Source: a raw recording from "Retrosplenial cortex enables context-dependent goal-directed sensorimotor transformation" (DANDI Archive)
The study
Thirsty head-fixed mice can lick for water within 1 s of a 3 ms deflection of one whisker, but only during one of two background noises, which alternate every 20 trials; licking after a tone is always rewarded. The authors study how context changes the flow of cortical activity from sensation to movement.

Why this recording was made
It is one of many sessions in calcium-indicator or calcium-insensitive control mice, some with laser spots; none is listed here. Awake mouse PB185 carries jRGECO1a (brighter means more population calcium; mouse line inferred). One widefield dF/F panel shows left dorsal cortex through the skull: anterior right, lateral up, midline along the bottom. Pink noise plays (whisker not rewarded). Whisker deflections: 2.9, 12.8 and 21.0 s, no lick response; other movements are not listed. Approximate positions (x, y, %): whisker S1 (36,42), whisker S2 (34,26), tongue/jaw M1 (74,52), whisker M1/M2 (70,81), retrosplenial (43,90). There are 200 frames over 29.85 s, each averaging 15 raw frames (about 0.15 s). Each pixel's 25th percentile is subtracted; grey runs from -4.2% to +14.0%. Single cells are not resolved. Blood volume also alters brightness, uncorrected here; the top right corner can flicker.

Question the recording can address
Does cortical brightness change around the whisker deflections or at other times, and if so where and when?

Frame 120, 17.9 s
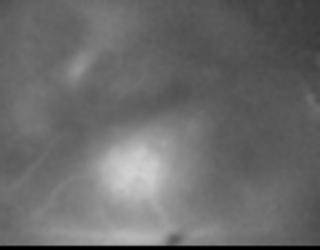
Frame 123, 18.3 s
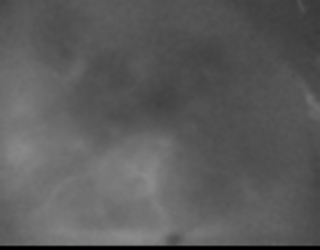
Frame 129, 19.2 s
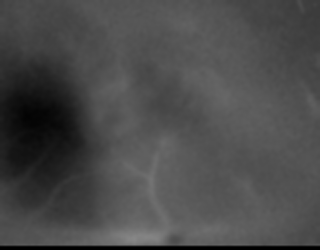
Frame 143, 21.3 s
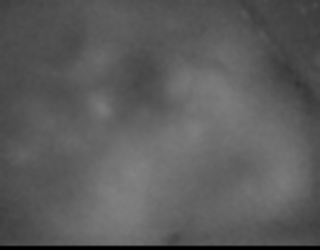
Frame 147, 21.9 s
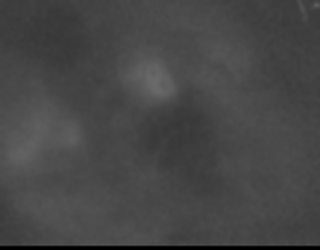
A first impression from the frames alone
Visual cortex falls to a deep, regional low for under a second in an awake mouse, then recovers. Frames show two separate lows at 18.8 s; the visual one grows to the display floor at 19.2-19.5 s with soft but definite limits, and the notes place its end by 20.0 s. Vessels stay in place and remain brighter than tissue, and most cortex is little changed, so shadow or sideways motion is unlikely. A smaller posterior low appears at 4.8-5.1 s. Inference: a local pause in firing (local off-period), suppression after movement ends, or a change in visual input such as eyelid closure. It follows the end of the medial surges by under a second.

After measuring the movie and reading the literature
Visual cortex dims locally for one second
In an awake mouse the back of the cortex, probably its visual part, briefly dims for about a second while motor areas change little; similar patches occur in the three other laser-free calcium movies opened and no such patch was seen in the one calcium-insensitive movie, so it looks like ordinary ongoing activity.

First, what could not be tested: no spikes, eye or body video, or blood channel accompany this movie, so cause and mechanism are inference.

What is seen is solid. At 18.75 s the posterior part of the left cortex begins to dim. Its position fits visual cortex, though no visual landmark is listed. It falls from +3.4% to the display floor of -4.2% and is back above zero by 19.8 s; it is more than 2% below the brain median for 1.05 s. At its widest it covers 8.7 mm2. A posterior midline patch dips separately at 18.75 s. Motor areas change little, vessels stay put, and all half-depth pixels lie in the posterior box. The nearest whisker deflection is later, at 21.0 s.

It is not rare in kind. The same parcel shows sustained lows in all four laser-free calcium movies, from three mice: 3, 3, 2 and 4. In one example from each the dark patch has the same regional form. A fifth calcium movie must be set aside: both of its sustained lows fall while a laser is on beside this region. Somatosensory cortex has its own lows in three of the four. The visual signal rises as well as falls and varies mostly below 1 Hz.

The control needs care. The single tdTomato movie has no low by the same test, but its display floor of -1.8% partly forces that. Scaled to its own noise it has a larger outlier, and raw changes of about 3 points in 0.3 s. What separates it is form: broad gradients or vessel-like lines, not this parcel. One control movie is thin support.

The best reading is a large trough of area-local ongoing activity (about 70%). The main event is the deepest seen, and lows in other movies stand out less against their own fluctuations. Less firing is likely; silence is untested.

The end-of-movement idea has the right order in 2 of 6 surge ends, neither exceptional, and a control surge scores the same. Eyelid closure stays open. A visual-retrosplenial rhythm is known, but here sampling is coarse and control coherence is as high. Averaging and baseline subtraction could not create the transient; this is a continuous excerpt.

The source passages searched show averages and correlations from task areas, no visual lows. Area-local ongoing fluctuations in awake task mice are already published. What is left is one further example.

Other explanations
(a) Suppression after movement, about 12%. For: the medial surge falls through half at 18.15 s and the low starts at 18.75 s; other2 has a surge end at 5.10 s and a low at 6.0 s. Against: those two rank only at the 11th percentile of 3 s windows, and the other four surge ends in calcium movies at 42, 49, 100 and 100% (one of them in other4 inside a laser trial); a tdTomato surge end also ranks at 11%. Movement is unlisted. (b) Eyelid closure or lost visual input, about 8%; untestable here. Against: a midline patch dips too, and S1 parcels have their own lows. (c) Part of a 3-5 Hz visual-retrosplenial rhythm, about 5%. For: dips at 129 and 131 coincide. Against: near the sampling limit, and the control shows 0.75-0.82 coherence. (d) Blood, motion or light, about 5%. Against: stable vessels, sharp regional form, surround little changed; for: fast raw changes also occur in the control. (e) Strict off-period versus weaker reduction of firing: not separable from the main reading without spikes.

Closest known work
Nearest, PMC6510533 (opened, passages): widefield voltage and calcium imaging in task mice; ongoing fluctuations local to individual areas, in visual areas larger than evoked responses. Same: area-local ongoing change in awake task mice. Differs: bilateral imaging, other indicators, no description of single deep lows in the passages read. Left as new: only one more example, in jRGECO1a, with its size and duration. PMC5648115 (opened, passages): awake delta-band GCaMP6 connectivity, focal visual networks; maps not events. PMC12894671 (opened, passages): 5 Hz voltage bouts in V1 with retrosplenial cortex, median 540 ms spontaneous; the present power is mostly below 1 Hz. PMC5883328 (opened, passages): running depolarizes then hyperpolarizes V1. PMC10015011 (opened, passages): more local voltage waves in awake cortex. PMC5444901, PMC9395246, PMC4686423 not opened; search openings only.

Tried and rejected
Counting other4: withdrawn. Its two sustained visual lows (1.5 and 11.6 s) lie in the two laser periods at the control site beside the left edge; 15 of 40 laser frames against 8 of 160 others are below -2% (frames). Stray light, inhibition or a seen flash cannot be separated. First reading, 4 of 4 replicates and absence in the control by the -2% test: narrowed for that and for the control's -1.8% floor. First blob list: dominated by registration borders in other2/other3. Lows only in quiet periods: 13-22% of frames in the low-brightness tercile against 0-2% in the high one in other6, other2, other3, but 0% in both in main; not claimed. Visual-retrosplenial fast rhythm: inconclusive. Processing: 15-frame averaging can only blunt a 1 s event; subtracting a fixed percentile per pixel shifts depth but cannot make a transient; main is one continuous 30 s excerpt, so no join falls here. Excerpt choice means rates cannot be generalised.

